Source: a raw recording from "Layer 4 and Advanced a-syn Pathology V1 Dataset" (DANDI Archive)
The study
Alpha-synuclein preformed fibrils, which seed Lewy-like aggregates, were injected into mouse primary visual cortex (V1), and neuronal calcium was later imaged there in living mice. One group (Scnn1a-Cre:GCaMP8s) covers layer 4 at 3-6 months; the other (Thy1-jRGECO1a) covers advanced pathology at 11-13 months.

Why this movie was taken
It is one of many runs collected to follow V1 activity. This Thy1-jRGECO1a mouse was imaged by two-photon microscopy 12 months after injection; the file does not say whether it got fibrils or was a control. The run is labelled DG, read as drifting gratings; stimulus times are not stored. jRGECO1a, a red calcium indicator in excitatory neurons, brightens when they fire and does not label aggregates. Left: fluorescence. Right: dF/F in the same field, against each pixel's 30th percentile, black 0% to white +40%; fine speckle is noise and embossed edges are tissue motion. The clip is raw frames 626-1225 of 1500, at 10 Hz, four averaged per frame (0.4 s), 0-59.6 s, rigidly aligned and smoothed in time and space, so brief events are blurred. Scale and orientation are not recorded. Nobody chose it for its content.

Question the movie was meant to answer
Which parts of this field, if any, change in calcium signal during the visual stimulation run, when, and how strongly?

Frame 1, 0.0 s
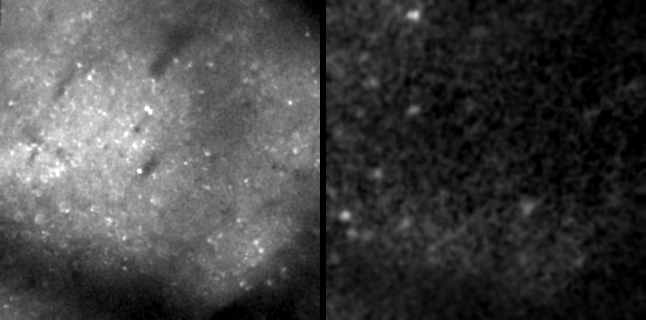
Excitatory neurons of mouse V1, mostly pyramidal cells under the Thy1 promoter, carry jRGECO1a here. Their somata sit in neuropil, a felt of dendrites and axons too fine to separate, which gives the diffuse glow. The dark elongated gaps are probably blood vessels, which hold no indicator. When a neuron fires, calcium enters through voltage-gated channels and the indicator brightens within tens of milliseconds. In V1 of other Thy1-jRGECO1a mice it loses half its signal in about 110-180 ms once spiking stops (PMC6181368), so a brief burst lasts little longer here than the movie's own averaging. In healthy V1, a drifting grating drives the cells tuned to its orientation and direction, so responses are usually sparse. The experiment asks whether that activity survives a year after injection, when alpha-synuclein aggregates could have altered excitability or synapses; this animal's treatment is unknown.

At this moment the network is modestly active. Neuropil calcium is up by about 5-6% in the left and lower field and by about 2% in the upper right. Fewer than about ten compact spots, probably somata or thick dendrites, stand higher, the strongest near the upper edge and at the left margin at roughly 25-30%. The small, intensely fluorescent puncta are mostly not raised in dF/F, so their brightness is not current firing; jRGECO1a accumulates in lysosomes in these lines (PMC6181368), which could explain many of them. Whether a grating is on cannot be told.

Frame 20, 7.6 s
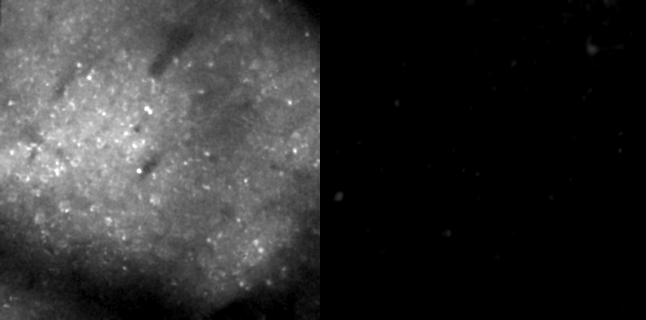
The network swings between shared activity and near silence, while individual neurons add short bursts on top. The neuropil signal, the summed calcium of many dendrites and axons, peaks at 0.4-0.8 s, most strongly in the lower field, and drops below baseline by 2.8 s. It rises across the whole field to about 6-7% at 4.0-4.4 s, flickers up again at 6.4-6.8 s, mainly on the left, and is about 5% below baseline by 7.6 s.

One probable soma beside a central vessel is raised at 1.2 s, not at 2.4 s, and strongly at 4.0 s, about 30%, suggesting separate bursts. A spot near the right edge joins it at 4.0 s at a similar strength. Different cells follow: an upper-left soma near 6.0 s, then two lower-left somata at 6.8 s, one reaching 30-35% as the weaker shared phase peaks.

Shared swings could reflect grating onset and offset, arousal or spontaneous synchrony; without stimulus times these cannot be separated. The non-responding puncta keep their brightness and sharpness through the drop at 7.6 s, so loss of shared input explains it better than axial movement.

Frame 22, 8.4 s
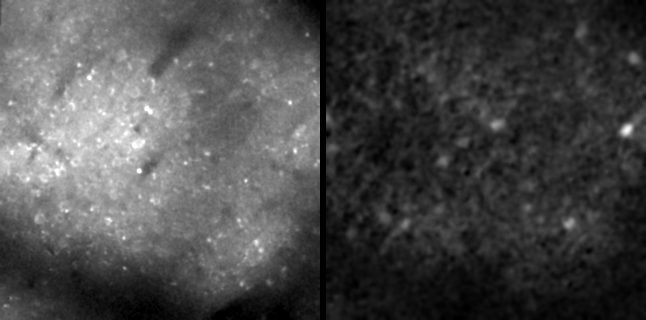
The network leaves its quiet phase within about 0.8 s, and a few neurons rise well above the shared signal. Neuropil calcium appears first in patches, most clearly in the upper right at 8.0 s, and by 8.4 s is raised across nearly the whole field by roughly 5-7%. One probable soma or thick dendrite near the right edge is already up at 8.0 s and reaches close to +40% at 8.4 s. Two others, near the centre and in the lower right, climb to perhaps 20-25%. Such uneven gains suggest a few strongly firing cells within broadly shared input; a grating onset or an arousal change could do this.

The rise is better explained by calcium than by movement. The small puncta stand out less at 8.4 s because the neuropil around them brightens, while their own excess brightness and width hold steady. A few become dark points in dF/F, as expected if they hold non-responsive indicator that stays constant while the tissue around it lights up.

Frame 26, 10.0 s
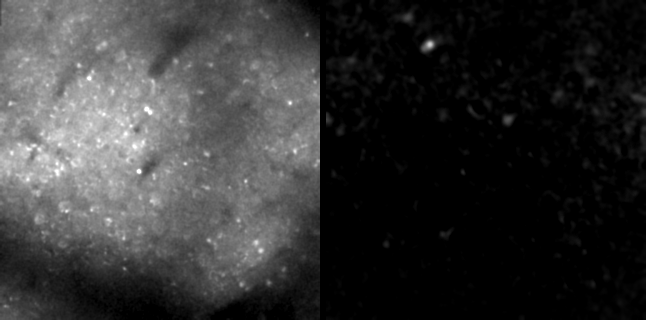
The shared activity ends within about a second, while individual neurons keep their own timing. Neuropil calcium peaks near 8.8 s at about 7%, eases by 9.2 s and collapses by 9.6 s, lingering longest in the upper left; by 10.0 s most of the field is at or slightly below baseline.

The firing cells take turns. The strong right-edge cell stays high to 8.8 s and is nearly gone by 9.6 s, a decay compatible with calcium clearance after firing stops. One central cell fades from 8.4 s, while a neighbour, the soma beside the central vessel, peaks near 8.8 s and follows. Against this trend, a probable soma in the upper left, already near 20% within the shared phase, climbs to about 30% at 10.0 s, and a weaker spot appears near the centre.

That opposite rise is probably genuine firing, perhaps from different tuning or spontaneous activity. Thin curved edges appear as the neuropil drops because the tissue slips sideways by a fraction of a cell width. The puncta lose only about 5% of their contrast, so withdrawal of shared input is the likelier cause of the field-wide fall.

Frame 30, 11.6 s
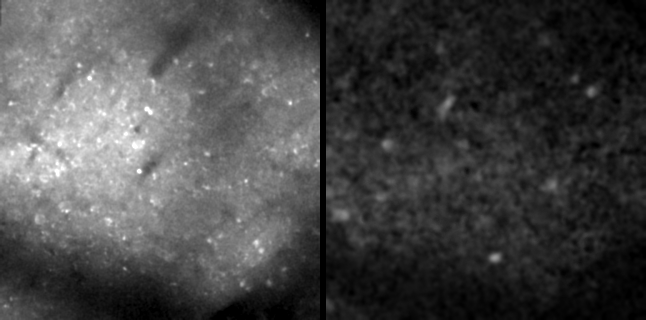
The network stays quiet until 10.8 s, then enters another shared active phase. Neuropil calcium begins rising by 11.2 s and by 11.6 s is up by about 5-6%, most clearly in the left and central field. Apart from the smaller flicker at 6.8 s, the swings near 0.6, 4.2 and 8.8 s and now this one come roughly four seconds apart. That would suit a repeating grating cycle or a slow spontaneous rhythm.

The active cells change as well. The upper-left soma, strongest at 10.0 s, fades almost completely by 10.8 s, consistent with calcium clearance after a short burst. A left-side cell rises weakly at 10.4-10.8 s, before the neuropil, and then declines. By 11.6 s several others reach roughly 15-25%, most clearly in the lower centre and upper right, along with an elongated structure that is probably a dendrite.

The brightest paired puncta again appear dark in dF/F against the rising neuropil, as expected if they hold non-responsive indicator.

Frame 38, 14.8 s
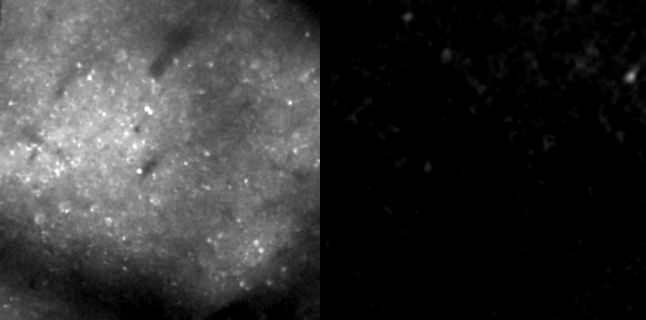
The network sustains this active phase for about three seconds, longer than the one around 8.8 s, while individual neurons join and leave it. Neuropil calcium is highest at about 12.4-12.8 s, roughly 10% on average and 10-15% in the lower field and upper left. It eases through 13.6 s and falls to or below baseline almost everywhere by 14.8 s, last in the upper right.

A left-side soma reaches close to +40% at 12.0-12.8 s and is down to about 20% by 13.2 s, as expected when spiking stops. The upper-right cell stays raised from 11.6 to 13.2 s, suggesting repeated spiking, while the probable dendrite fades by 12.8 s. A lower-left cell shows as a faint ring, consistent with indicator excluded from the nucleus. A cell at the upper right edge instead brightens at 14.0-14.4 s, to about 30%, while the neuropil around it is the last to fade, so it may follow a later local input.

Waning shared input could explain the whole decline, including the abrupt last step: the non-responding puncta stay as bright and sharp as before, so no focal shift is needed.

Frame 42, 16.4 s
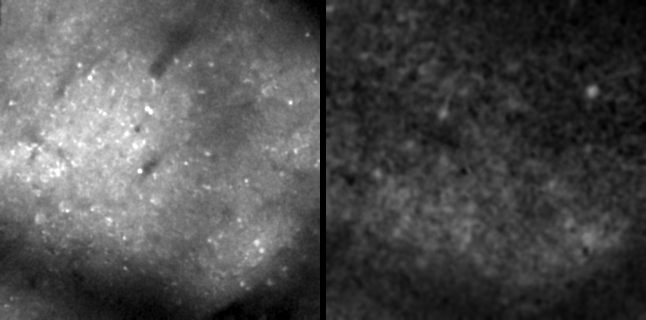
The network falls into its most complete silence so far, then restarts within about 0.8 s. From 15.2 to 15.6 s almost no neuropil or somatic calcium rises above baseline; raw fluorescence drops about 7% below it, more in the lower field than the upper. That uneven depth, with the non-responding puncta undimmed, suggests that activity itself falls away. The cell at the upper right edge fades over these frames, as expected when firing stops and calcium is cleared.

Neuropil calcium returns faintly at 16.0 s in the upper left and lower field, then by 16.4 s covers most of the field, strongest in the lower half at roughly 8-9% against about 5% in the upper right. This uneven recovery suggests that input reaches some local populations more strongly. An upper-right soma reaches perhaps 20-25% in one 0.4 s step, suggesting a burst. Near the upper centre, a smaller cell body brightens with a thin process attached, probably its dendrite filling with calcium too. A grating onset or spontaneous synchrony could drive this restart.

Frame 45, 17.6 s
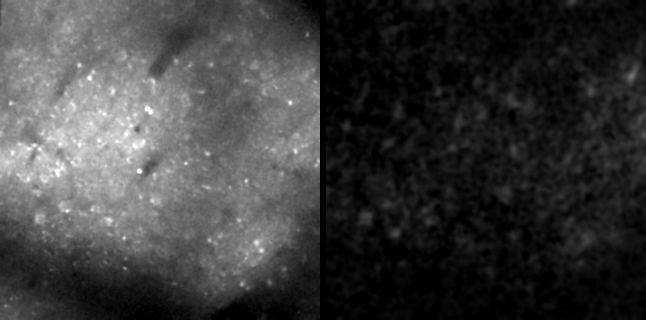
The restarted network completes a short active phase, with neuropil calcium up for only about 1.5 s, roughly half as long as the phase around 12 s. The neuropil peaks at 16.8 s, still strongest in the lower half at very roughly 10-15%, eases by 17.2 s and is near or below baseline almost everywhere by 17.6 s, last in the upper right.

The upper-right soma reaches about 30-35% at 16.8 s, declines at 17.2 s and is almost gone at 17.6 s, consistent with one brief burst followed by calcium clearance. Several lower-left cells join at 16.8 s and remain faintly raised after the neuropil falls, so they probably fired later or for longer. At the right edge, an elongated structure, possibly a dendrite, brightens only at 17.6 s.

The small upper-centre cell and its process largely fade within 0.4 s. That is ordinary for this indicator, which halves in about 110-180 ms in Thy1-jRGECO1a neurons (PMC6181368), so a very short burst with calcium filling the process is enough. The puncta only seem to sharpen as the neuropil falls away around them, so the collapse is probably a real loss of shared input.

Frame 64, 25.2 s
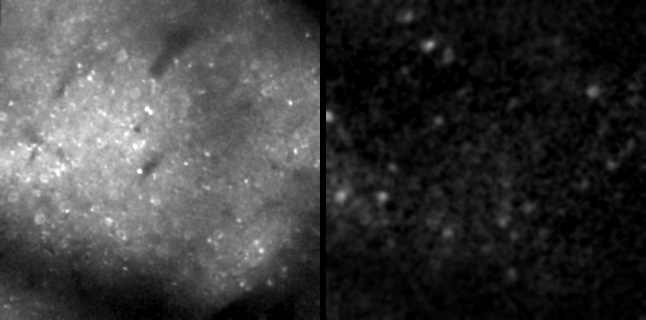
The network passes through a long shared phase that starts in the lower left, a near-complete pause, and a second, briefer shared phase. At 18.8 s neuropil calcium is raised mainly in the lower left and is below baseline in the upper right. It reaches about 8-9% in the lower left at 19.2-19.6 s and extends to the upper left, but the upper right joins only at 21.6 s, as the rest fades. The puncta stay sharp in both halves of the field, so a tilting focal plane is an unlikely cause; activity may spread across cortex, or neighbouring populations may receive input at different times.

The soma beside the central vessel brightens to about 30% at 20.0 s and is nearly gone by 21.6 s, a brief burst that is also clear in raw fluorescence. From 22.8 to 23.6 s nearly everything is about 5% below baseline, consistent with shared silence.

Neuropil calcium returns across the field at 24.4 s, about 4%, and is already waning by 25.2 s. A right-side cell, two lower-left cells and an upper-left soma rise with it. The upper-left soma, which showed only traces during the pause, is still climbing at 25.2 s, so it probably has some input of its own; the others may simply respond most strongly to the shared drive.

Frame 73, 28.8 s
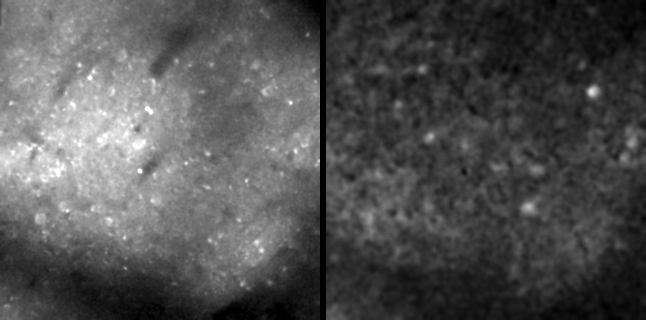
The network falls into its deepest pause so far, then returns to shared activity within about 1.5 s. Before the pause, a weak shared phase runs through the upper field at 25.6-26.0 s, about 5%, and the upper-left soma peaks with it near 40%; the two lower-left cells are gone by 26.4 s. At 27.2 s no part of the field exceeds baseline, and raw fluorescence is about 11% below it. The non-responding puncta are not dimmed and stay sharp, so neither lower illumination nor lost focus explains this. The dark margins fall too, probably because their glow is scattered light from the same neuropil. A withdrawal of shared input is the likeliest cause.

The upper-left soma reappears first, alone, at 27.6 s, then disappears into the neuropil signal by 28.8 s. Faint patches return at 28.0 s, and by 28.8 s neuropil calcium is up nearly everywhere, roughly 10-13% in the lower field. The soma beside the central vessel flares briefly at 28.4 s, at about 20%. The right-side cell rises with the neuropil and reaches about 35%, as it did at 24.4 s, and a lower-centre-right cell reaches perhaps 25-30%.

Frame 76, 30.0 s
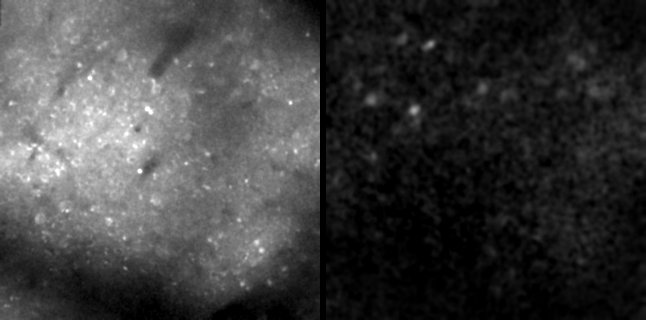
The shared active phase ends within about a second, and firing passes from right-side neurons to a small upper-left group. Neuropil calcium is still raised at 29.2 s, weakens across the field by 29.6 s and is near baseline by 30.0 s, most completely in the lower left, where it had been strongest. Faint signal lingers in the upper and right field, so shared input probably wanes unevenly.

The right-side cell stays near 35-40% at 29.2 s, declines at 29.6 s and leaves only a trace at 30.0 s, as expected when spiking stops and calcium is cleared. The lower-centre-right cell fades earlier. Against the falling neuropil, several upper-left somata or thick dendrites rise from 29.6 s, the strongest reaching about 20-25%, probably on selective or spontaneous input.

The soma beside the central vessel, active just before, returns to rest over this interval: its filled body dims and leaves only the sharp puncta within it, probably lysosomal indicator. Its calcium has fallen; the puncta elsewhere hold their sharpness, so no focal shift is needed.

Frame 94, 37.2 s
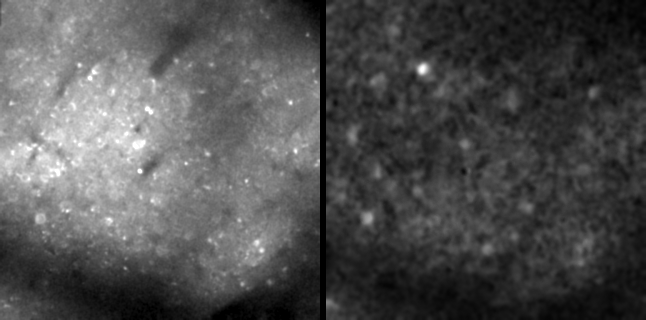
The network passes through a run of weak, regional active phases, then enters a fuller one by 37.2 s, while particular neurons fire repeatedly. Neuropil calcium is about 4% below baseline at 30.8 s and starts again in the lower left at 31.2 s. It reaches about 5-6% in the lower and upper left at 32.0 s, with the upper right almost silent. The upper field has a faint turn of its own at 34.0-34.4 s. The lower field rises again at 35.2-35.6 s, to about 7%, falls away by 36.0-36.4 s, and by 37.2 s nearly the whole field is up by roughly 6-10%. This lower-first order resembles 18.8 s; the puncta stay sharp in both halves, which favours spreading or staggered input over a tilting focal plane.

An upper-left soma reaches 35% at 32.4 s, fades by 33.6 s, returns to about 30% at 35.2 s and nears +40% at 37.2 s, while another active at 30.0 s reappears at 34.0-34.8 s; such recurrence suggests repeated bursts, perhaps stimulus-driven. A lower-left soma also reaches about 25% at 37.2 s.

The soma beside the central vessel brightens at 34.8 s and peaks at 35.2-35.6 s, above 20%, in raw fluorescence and dF/F together, as a firing cell should.

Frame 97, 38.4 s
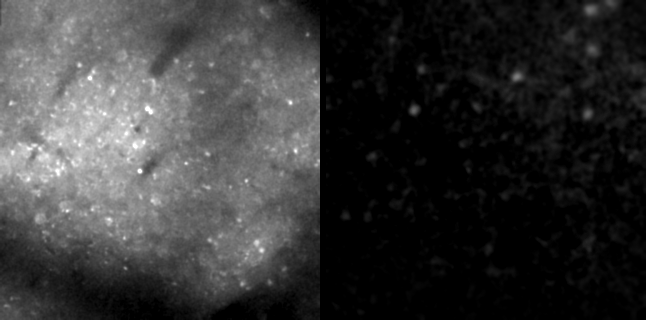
The network ends this shared active phase in under a second, as firing passes to a different, mostly upper set of neurons. Neuropil calcium holds through 37.6 s, weakens by 38.0 s and is at or below baseline almost everywhere by 38.4 s, lingering faintly in the upper right, as it did near 14 and 30 s.

The upper-left soma steps down from about +40% to a trace over 1.2 s and the lower-left soma follows, as expected when spiking stops and calcium is cleared. A lower-centre cell and the soma beside the central vessel peak later, near 37.6 s, at about 20%. Against the decline, another upper-left soma, one right of the upper centre and several near the upper right edge stand at perhaps 15-25% by 38.4 s, probably on selective or spontaneous input or on the input that still lingers there.

As the vessel-side soma dims, its fixed puncta stand out again, as at 30.0 s. This pairing with the neuropil follows from the cell taking part in the shared phase; puncta elsewhere keep their brightness and width, so the collapse need not come from focal movement or behaviour.

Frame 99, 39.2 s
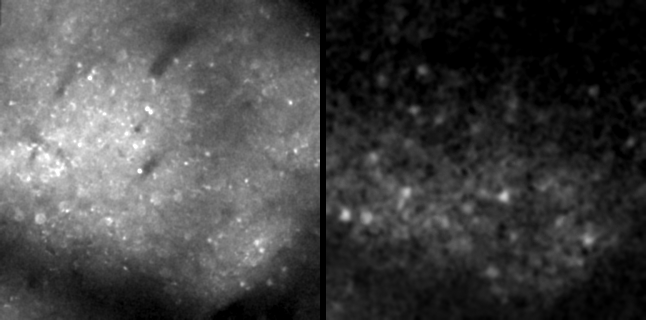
The network restarts within about 0.8 s, but mainly in the lower part of the field, and firing moves there from the upper cells. The upper-right neurons fade by 38.8 s and are nearly gone by 39.2 s, as expected when spiking stops and calcium is cleared. One upper-left soma holds through 38.8 s and then declines. Meanwhile neuropil calcium appears faintly in the lower half at 38.8 s and reaches very roughly 10-15% by 39.2 s in places, while the upper field stays low.

Two neighbouring lower-left somata and a lower-central cell rise with this neuropil, the strongest to about 30%. Another cell brightens together with a short attached process, probably its proximal dendrite.

This is another lower-first start, after 16.4, 18.8 and 35.2 s, so local populations there may receive shared input earlier or more strongly. The non-responding puncta keep their brightness and width in both the upper and the lower field, which speaks against a repeated tilt of the focal plane and favours real firing.

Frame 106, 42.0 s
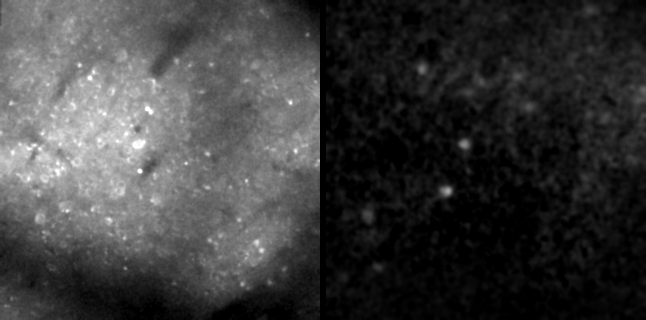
The network completes its lower-first active phase, hands over to a weaker one in the upper field, then goes nearly silent except for a few selected neurons. Neuropil calcium in the lower half peaks at 39.6-40.0 s, about 15%, while the upper field reaches about a third to a half of that. It has mostly gone by 40.8 s. A second rise of about 5-6% then crosses the upper left at 41.2 s and the upper right at 41.6 s. A lower-right soma nears +40% at 39.6 s. One of the paired lower-left somata fades first as its neighbour strengthens to 40.0 s, then slowly declines over more than a second, so its spiking probably outlasted the shared input.

From 40.8 s, a ring-shaped soma left of the lower central vessel rises to about 30-35% by 41.2-41.6 s, while an upper-left soma reaches a similar level with the upper-field phase and largely fades by 42.0 s. The ring-shaped soma lies where the neuropil is quiet, so its burst is probably selective or spontaneous.

The soma beside the central vessel starts to fill at 41.2 s and peaks at 41.6 s, about 25%, in raw fluorescence and dF/F together, over neuropil that is nearly silent. The puncta keep their sharpness, so this is probably firing.

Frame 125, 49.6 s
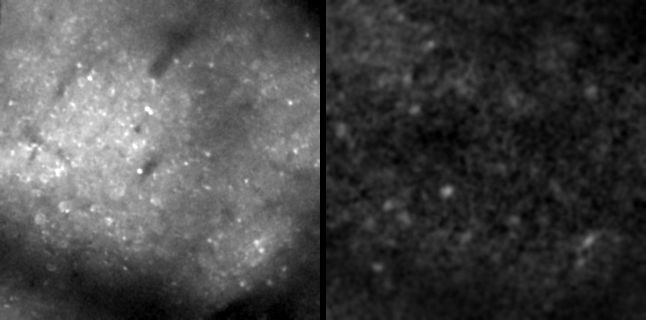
The network alternates between its lower and upper populations across two four-second cycles, and some of the same neurons fire again. After a pause at 42.8 s, neuropil calcium starts in the lower left at 43.2 s and is up over most of the field by 44.4-44.8 s, strongest at the lower right, about 8-9%. It is nearly gone by 45.6 s. A weak phase of about 3-5% follows in the upper right at 46.0-46.4 s, with two somata on its lower border near 20-25%. Lower-field calcium returns by 48.0 s, peaks near 8-10% at 48.4 s, then weakens by 49.6 s as the upper field rises.

At 47.2 s the field drops about 10% below baseline, as at 27.2 s. The non-responding puncta are not dimmed, so an illumination drop is unlikely; the dark margins probably fall because their glow is scattered from the same neuropil.

A lower-left and a lower-centre soma burst at 48.4-48.8 s, about 25-30%, and are dim or gone by 49.6 s. The ring-shaped soma beside the lower central vessel is then active again, and a lower-right structure raised at 44.8 s reappears. The soma beside the central vessel stays at rest throughout, showing only its fixed puncta, although it had fired together with the ring-shaped soma at 41.6 s; the two are therefore not locked together.

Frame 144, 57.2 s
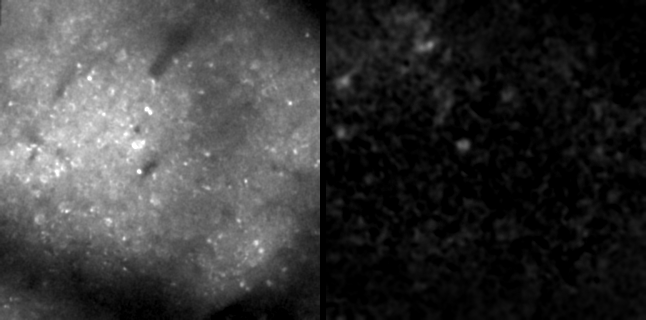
The network runs through an upper-field phase, sparse firing, a second upper-field phase, a pause and a lower-first phase. At 50.0 s neuropil calcium peaks in the upper left at about 9%. From 50.0 to 51.6 s the puncta truly broaden and lose up to 14% of their contrast, so a focal shift may add or remove cells then. By 52.0 s right-side neuropil is below baseline, yet a right-edge cell nears or exceeds +40% and is also clear in raw fluorescence. Its teardrop shape is probably a soma with a calcium-filled proximal dendrite. It dips by 52.8 s and bursts again at 53.6 s, with the puncta sharp, as upper-right neuropil rises to about 6%; it is gone by 54.8 s. An upper-left soma fires in the same two episodes, at or above +40% at 50.0-50.8 s and about 25% at 53.6 s.

At 54.8-55.2 s the field falls 7-8% below baseline with the puncta undimmed, which points to a withdrawal of shared input. One lower-centre-right cell stays faintly above baseline and reaches about +40% at 56.0 s beside an active neighbour, so its burst probably began before the neuropil returned, lower field first. Both have faded by 57.2 s.

The soma beside the central vessel brightens at 56.4-56.8 s, to about 25%, in raw fluorescence and dF/F together, and is already fading by 57.2 s.

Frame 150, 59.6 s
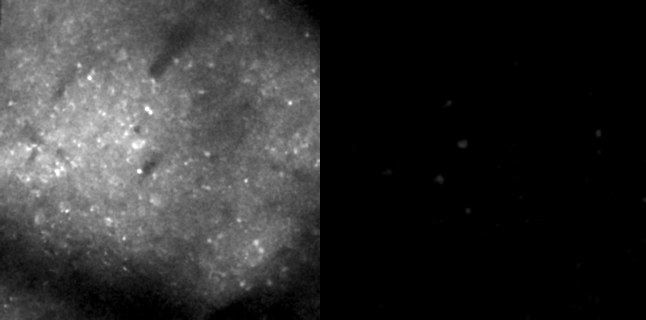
The network makes one last shared response, mainly in the upper and right field, then ends in a near-complete pause. Neuropil calcium builds from 57.6 s, peaks near 58.0 s at about 5-7% in the upper field, and falls below baseline by 58.8 s. An upper-left soma, active before this rise, outlasts it and fades by 59.2 s, suggesting firing beyond the shared input. Several right-side cells also stay raised at 58.4 s as the neuropil weakens, then fade as calcium is cleared.

From 58.8 to 59.6 s the field lies 4-6% below baseline. The non-responding puncta are as bright and sharp as before, so a withdrawal of shared input explains the pause better than a fall in illumination. The soma beside the central vessel rests during the shared rise and brightens again from 58.8 to 59.2 s, clearly in raw fluorescence and by about 10% in dF/F. As other puncta do not change, this is probably a burst of its own against the silent neuropil, though a weak one. The few other weak spots may be residual firing.

This neuron-by-neuron activity shows that firing persists here, but not whether gratings drove it or pathology altered it.

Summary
Excitatory V1 neurons carrying jRGECO1a worked on two levels here. Their dendrites and axons, summed as neuropil, rose and fell together by about 4-10% averaged over the field and up to about 15% in the lower field, while scattered somata gave larger bursts of about 20-40% or more.

Shared activity peaked near 0.6, 4.2, 8.8, 12.6, 16.8, 19.6, 24.4, 28.8, 32.0, 35.6-37.2, 39.6, 44.6, 48.4-50.0, 54.0, 56.4 and 58.0 s, with a smaller peak at 6.8 s. The rhythm is close to four seconds. Pauses below baseline came near 2.8, 7.6, 15.2, 23, 27.2, 30.8, 42.8, 47.2, 52.8, 55 and 59 s, the deepest about 10% down. Within many cycles the lower field rose first and the upper right last, and late in the movie they took turns (39.6 then 41.6, 44.8 then 46.0, 48.4 then 50.0 s).

Different neurons led in different phases, and some burst as the neuropil fell (10.0, 41.6 and 52.0 s), probably on selective or spontaneous input. Most somatic signals halved within 0.8 s, which is what a brief burst looks like once blurred by the movie, so only longer plateaus imply continued spiking.

Movement and illumination explain little. The non-responding puncta, probably lysosomal indicator, kept their brightness and sharpness through the swings and the deep pauses, except for a real focal softening at 50.0-51.6 s. The patch beside the central vessel is a soma that fires repeatedly over its own fixed puncta.

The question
The movie answers this partly. It shows where, when and how strongly calcium changes, but not whether gratings cause it. Neuropil changes across the field, most in the lower half (about 15% at 39.6 s). Individual somata change most: a right-side cell rises with most shared phases, to about 35% at 16.8 and 29.2 s; a lower-centre-right cell reaches about 40% at 56.0 s; a left-margin cell is raised at 0.0, 12.0 and 39.2 s; a central vessel-side cell reaches 20-30% at 4.0, 20.0, 35.6, 41.6 and 56.8 s. Most small bright puncta do not respond. Without stimulus times or treatment, neither visual tuning nor an effect of pathology can be judged.

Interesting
1. Shared phases recur at a period of 4.0 s, far more regularly than expected by chance (about 1 in 1,000). Another grating run from this mouse has the same 4.0 s period, and one from a second mouse peaks there too, though not beyond chance. A grating run from a third mouse and two spontaneous runs, one from this mouse, lack it. A repeating grating cycle is therefore the best guess, at moderate confidence; aligning the full recordings with stimulus and running records would test it. In other V1 work, neuropil followed moving gratings more reliably than nearby somata did (PMC5519560).

2. At the 4 s period the lower field leads the upper right by about 0.7 s. Populations there could receive input earlier through retinotopy, respond to onset where others respond to offset, or pass on a travelling wave. Confidence in the delay is fairly high, because puncta show no matching focal tilt, but its cause is open; another grating run from this mouse, in a different field, shows a weaker gradient of another direction. Retinotopic mapping would separate these.

3. The same somata fire in separate phases: about half of 78 active sites flared three times or more. They could be neurons reactivated by a repeating stimulus, or unusually excitable cells. Confidence in recurrence is high, in its cause low. Repeated orientation trials and dark recordings, followed by phospho-synuclein staining of the same cells, would test tuning and any link to pathology.

